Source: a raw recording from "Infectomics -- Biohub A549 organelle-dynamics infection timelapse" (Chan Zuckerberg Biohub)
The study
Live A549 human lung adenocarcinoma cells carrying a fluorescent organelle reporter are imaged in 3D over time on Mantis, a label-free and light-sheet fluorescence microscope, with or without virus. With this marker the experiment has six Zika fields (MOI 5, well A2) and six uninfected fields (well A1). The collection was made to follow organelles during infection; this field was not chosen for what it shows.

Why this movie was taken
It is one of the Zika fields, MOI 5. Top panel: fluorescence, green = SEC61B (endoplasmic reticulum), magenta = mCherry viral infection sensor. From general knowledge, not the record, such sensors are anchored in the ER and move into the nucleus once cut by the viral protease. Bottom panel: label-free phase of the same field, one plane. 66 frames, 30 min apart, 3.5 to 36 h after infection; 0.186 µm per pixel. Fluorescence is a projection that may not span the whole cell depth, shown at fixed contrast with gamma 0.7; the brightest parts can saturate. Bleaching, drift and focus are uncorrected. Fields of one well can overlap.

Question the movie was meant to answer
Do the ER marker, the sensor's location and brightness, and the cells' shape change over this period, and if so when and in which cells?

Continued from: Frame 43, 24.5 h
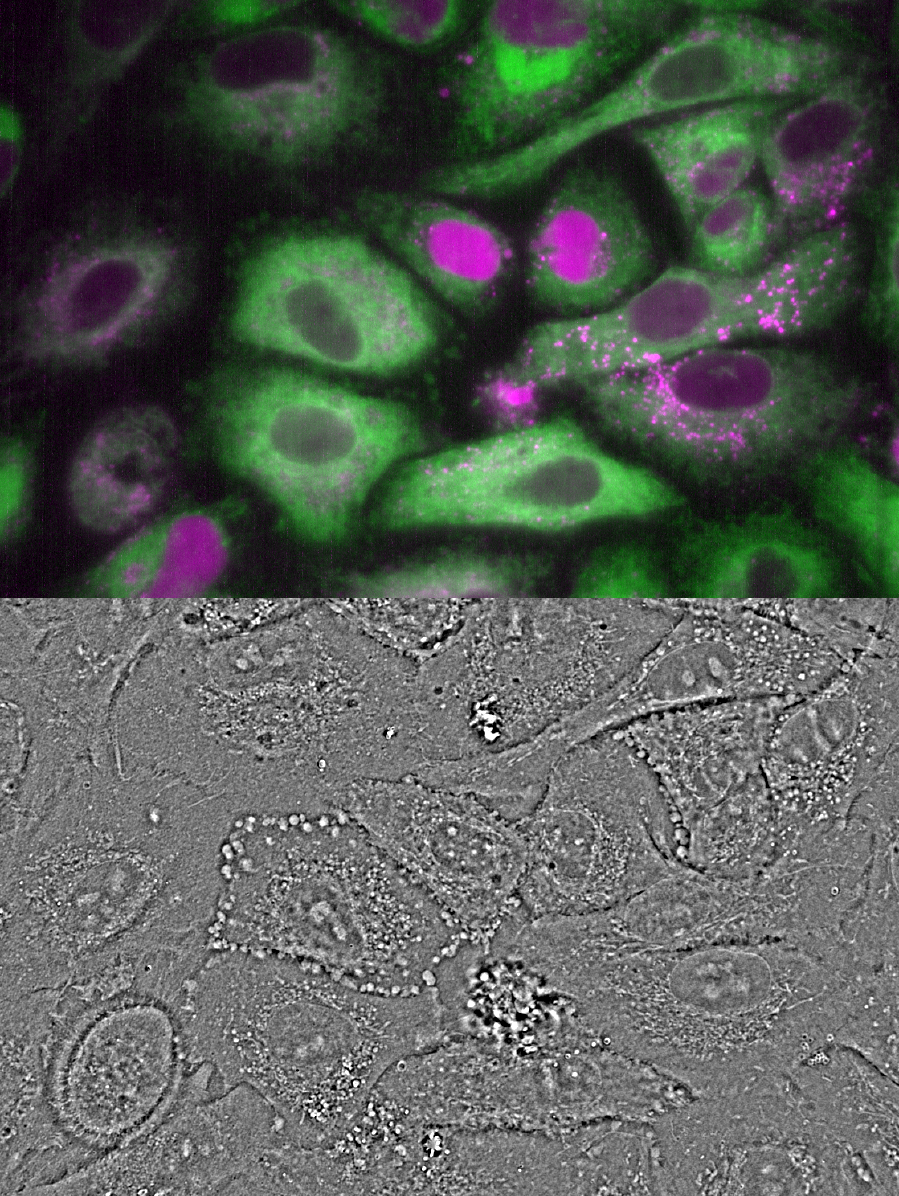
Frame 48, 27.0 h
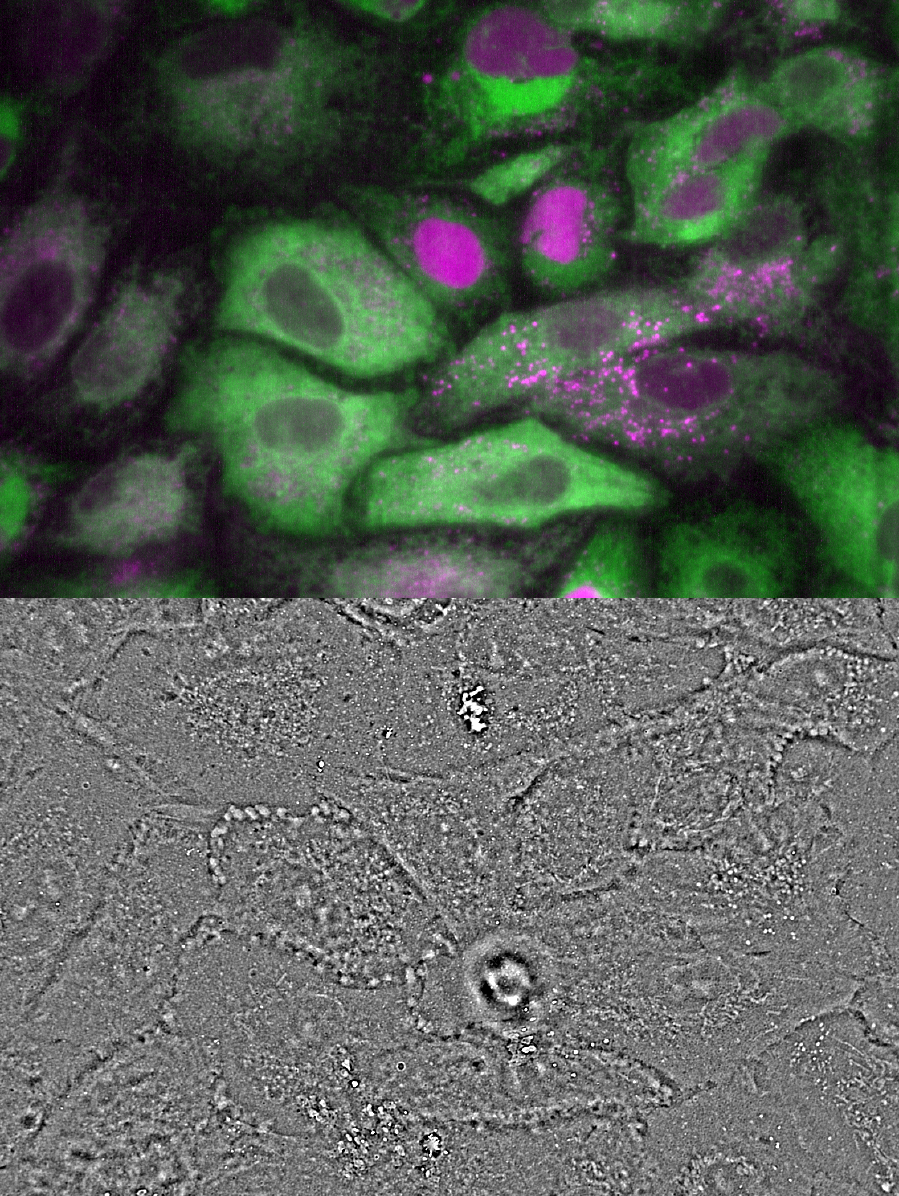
The rounded cell beyond the recently divided pair completes mitosis: two bodies by 25.0 h, flattened daughters with smooth, sensor-dim nuclei by 27.0 h.

The dead small cell is being cleared from the sheet. Its sensor-bright fragment fades by 26.0 h, and its blebbed mass condenses into a round, out-of-focus body, probably lifting off. The puncta-rich cell next to it moves in, its nucleus advancing roughly 13 µm as puncta spread into the new front. Contact release probably permits this, and its nucleus remains dim.

The central cell's daughters keep bright nuclei and stay spread, so probable cleavage still does not predict rapid death. Their ER-bright neighbour's two nuclei retain moderate sensor, strengthening that hint of cleavage. The bright nucleus below the lower daughter turns irregular at 26.0 h and is nearly gone by 27.0 h. Phase shows no mitotic rounding and the cell has not left the field, so envelope rupture or early death is more likely than division.

The long-tailed ER-bright cell above moves away by about 19 µm, leaving an ER-rich tail segment that looks isolated, though a thin process may still connect it.

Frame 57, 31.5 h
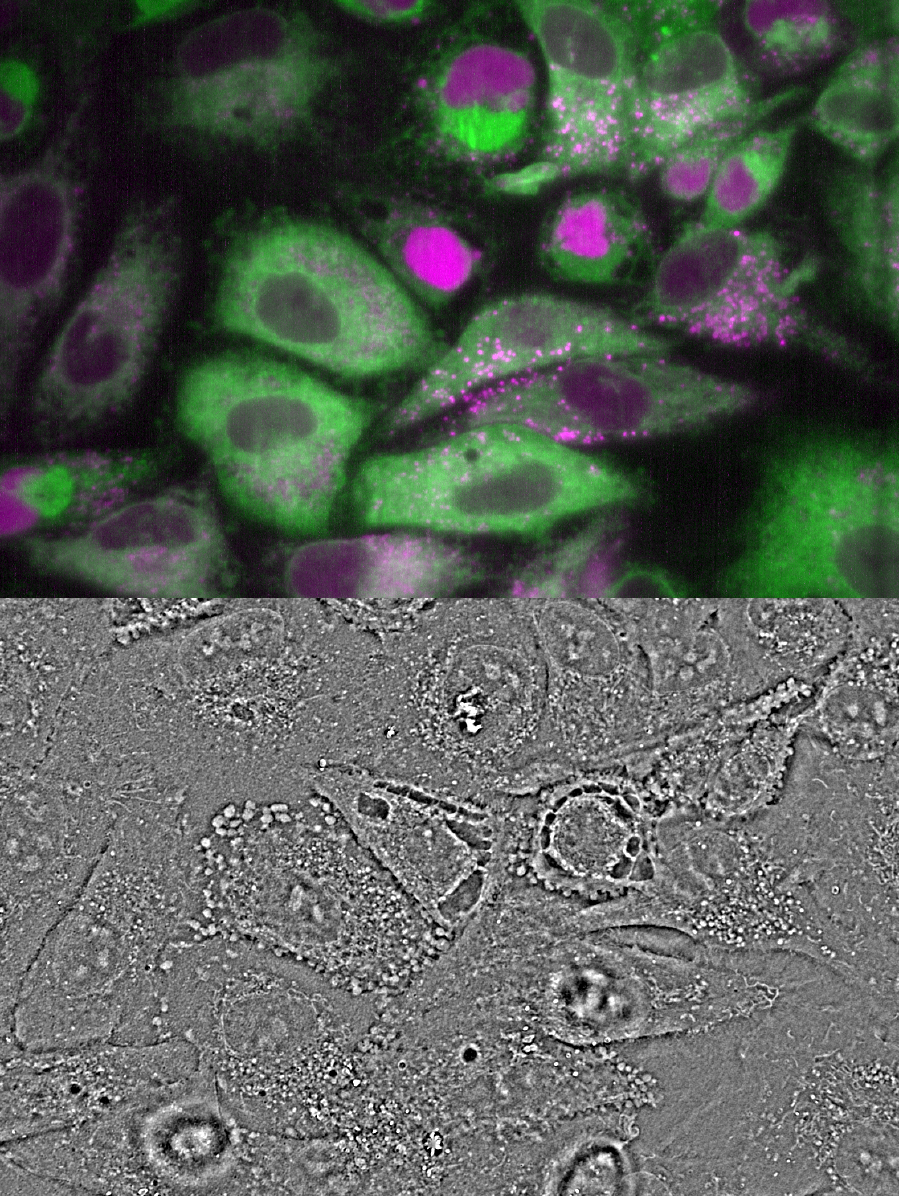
Two more cells with sensor-positive nuclei die. The cell below the lower daughter, whose nuclear mCherry had just been lost, becomes a coarsely blebbed mass by 27.5 h and then a round, raised remnant. An ER-bright cell at the field edge below the bright spindle-shaped cell, with a very bright nucleus until 28.5 h, breaks into ER-rich blebs by 29.5 to 30.0 h. Apoptosis is likely in both; infection as the cause is plausible but unproven.

Both daughters of the central cell change shape markedly. The right-hand daughter contracts and vacuolates first, by 28.5 h; its sister follows by 29.5 to 30.0 h. By 31.5 h one is round and ringed by vacuoles, its ER drawn around a shrunken, notched nucleus, while the other is triangular with vacuoles up to about 8 µm long. Both nuclei keep their mCherry. Zika can cause paraptosis-like, ER-derived vacuolation in other cells (PMC6971992), but these peripheral vacuoles could equally be macropinosomes, and an uninfected cell can also carry a ring of vacuoles.

The dense ER mass above this pair stays pressed against its indented, sensor-positive nucleus. The ER-bright neighbours with moderate nuclear sensor narrow, and their nuclei shrink and brighten. The sensor-dim pair keeps its spread ER, although the upper cell's blebs enlarge, so blebbing alone does not track cleavage.

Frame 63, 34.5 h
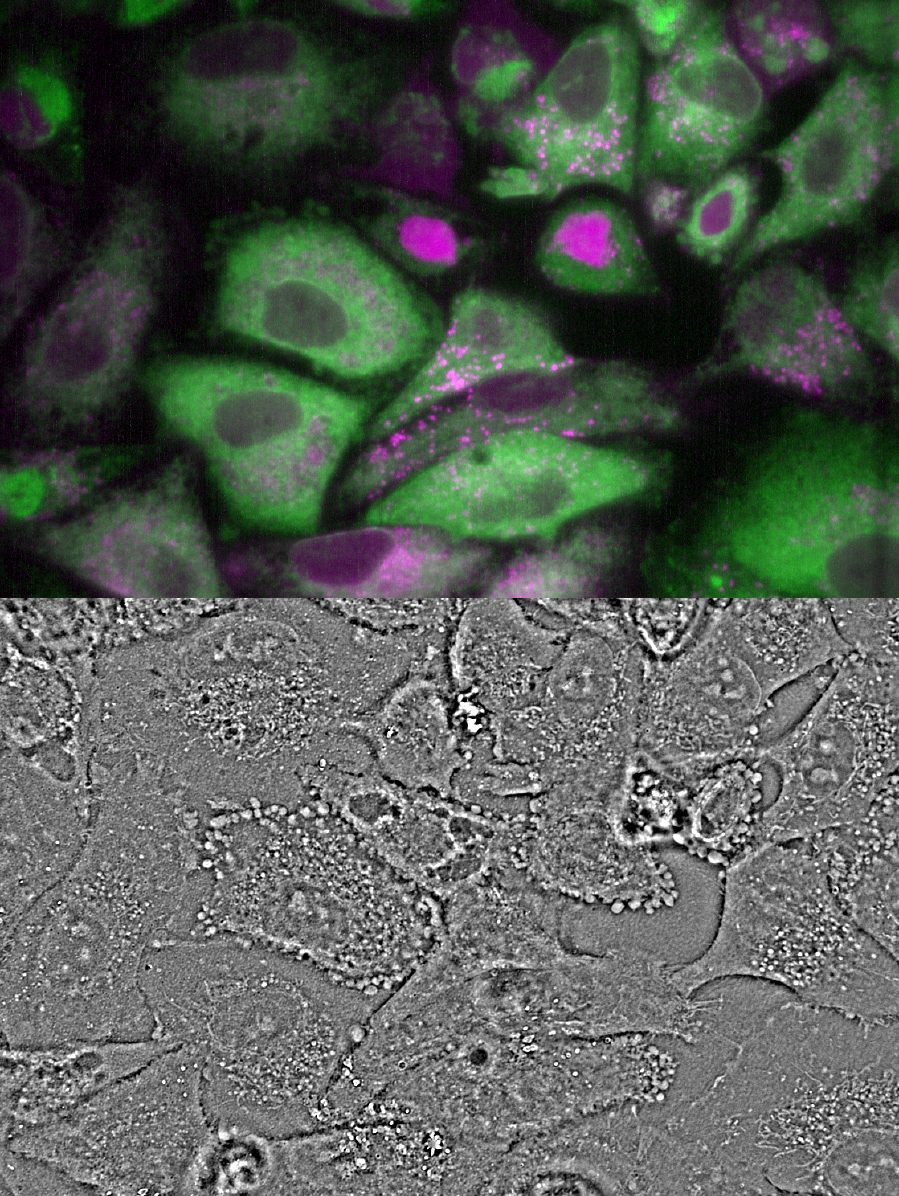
Two cells with probable sensor cleavage meet different fates. One of the ER-bright neighbours with moderate nuclear sensor dies by 32.0 h: its nuclear mCherry vanishes within half an hour, and a coarsely blebbed mass takes its place. Apoptosis is likely, but infection as the cause is unproven. Its surviving sister rounds into a small oval, perhaps also stressed. At the upper field edge an ER-bright cell blebs by 33.5 h and rounds up, probably dying too, though its sensor is out of view.

The cell with the dense ER mass probably divides. At 33.5 h its nuclear mCherry spreads through the cell and its ER mass frays; it rounds at 34.0 h and gives two bodies by 34.5 h. One carries most of the condensed ER, suggesting unequal inheritance of that mass, though rupture and fragmentation remain possible.

The central cell's right-hand daughter loses its vacuoles by 33.5 h and respreads its ER with a bright nucleus, while its sister's vacuoles persist but shrink. This reversal weakens the earlier reading of advancing viral stress and favours macropinosome-like vacuoles. Nearby cells retract, opening a smooth-edged gap, probably through contractile tension.

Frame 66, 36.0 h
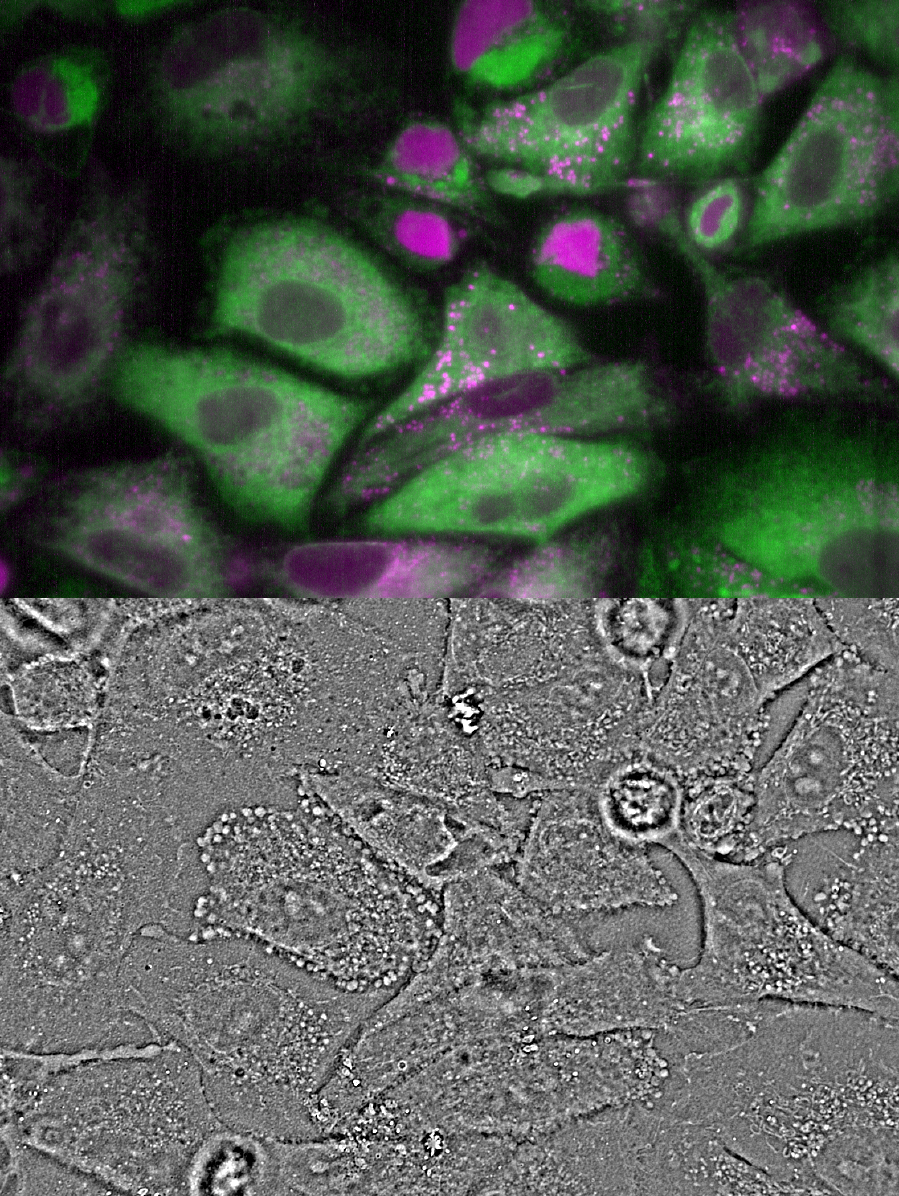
The cell with the dense ER mass has completed division. Both daughters refill their nuclei with mCherry by 35.0 h, and the nuclei then enlarge as the cells spread, making rupture unlikely. The upper daughter carries most of the condensed ER, pressed against a flattened nucleus, while the lower has a small clump. The mass therefore outlasts mitosis and is inherited unequally. A viral replication compartment could behave this way, but so could an ER aggregate.

The central cell's daughters keep bright nuclei, and the left one's vacuoles shrink further, again arguing against steady decline. The dead ER-bright cell's remnant rounds up and loses sensor, probably as it detaches, while its sister stays compact with a notched, sensor-positive nucleus.

By 36 h, probable cleavage thus began in one cell around 11 h and spread unevenly. It accompanies division, death and recovery alike, while many neighbours' nuclei stay dim. Uninfected fields of the same cells show neither strongly sensor-filled nuclei nor dense ER masses beside such nuclei, even in cells with very bright SEC61B, so both changes are best explained by infection. The deaths are less certain: the clearest ones struck sensor-positive cells, but the numbers are small.

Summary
Zika builds its proteins and replication sites on the ER. The sensor presumably sits there until viral protease frees its mCherry to enter the nucleus. Until about 10 h, the A549 cells migrated and exchanged places, with sensor-dim nuclei and spread ER. The central cell's nucleus overtook its cytoplasm at about 11 h and was clearly brighter by 12.5 h. The small cell followed by 13.5 to 15 h, a daughter of the cell that divided in the gap by 17.5 h, and others later, while many nuclei stayed dim. Probable cleavage did not stop the cell cycle: the central cell divided around 22 to 23.5 h, and both daughters refilled their nuclei with sensor. Four sensor-positive cells died: the small cell at 23.5 h, the cell below the lower daughter at 27.5 h, an ER-bright cell at the field edge by 30 h and an ER-bright daughter by 32 h. From about 20 h a few cells carried dense, one-sided ER; one of them divided at 33.5 to 35 h. The central cell's daughters contracted and vacuolated around 28.5 to 31.5 h, then partly recovered.

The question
Yes for a subset of cells. Sensor location and brightness clearly change: compare the central cell at 10 h with 12.5 and 15 h, its daughters at 24.5 and 36 h, and the small cell at 15 h. SEC61B organisation changes strongly in only a few cells, as the dense mass from 20 h to 36 h shows; many neighbours keep spread ER. Three uninfected fields show neither strongly sensor-filled nuclei nor dense ER beside them, while two other Zika fields show both, so these two changes are best assigned to infection; fields of one well may overlap, so this is not a count of independent replicates. SEC61B brightness cannot be separated from cell thickness, focus or bleaching. Shape changes throughout, mostly through migration and mitosis, which also occur in uninfected cells. Coarsely blebbed deaths were not seen in sampled frames of the uninfected fields, which makes a viral cause plausible but, with so few deaths, not established. Dim nuclei do not prove absence of infection.

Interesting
1. Condensed ER persisted through division and passed mostly to one daughter (33.5 to 36 h). Zika is known to concentrate host ER in perinuclear replication compartments (PMC10754076) and dense tubular matrices (PMC7708840), and uninfected cells with very bright SEC61B formed no such mass, which favours a viral compartment over simple overexpression. Its identity is still unproven. Staining for dsRNA and NS3, with electron microscopy, would test this.

2. The upper daughter of the large SEC61B-bright cell kept marginal blebs from 15 to 36 h, while its sister became mostly smooth and both nuclei stayed sensor-dim. Cells with the same persistently beaded margin occur in an uninfected field, so this need not be viral. Weak membrane-cortex attachment is a guess; imaging actin and phospho-ezrin, and inhibiting myosin II, would test it.

3. The central cell's daughters vacuolated and contracted while retaining nuclear sensor, then one lost its vacuoles by 33.5 h and respread. Reversible macropinocytosis or a survivable ER stress response could explain this. I am confident of the reversal, but not of the vacuoles' origin; an uninfected cell can be ringed by vacuoles too. Fluorescent dextran uptake, an ER-lumen marker and a viral protease or replication inhibitor would distinguish these.

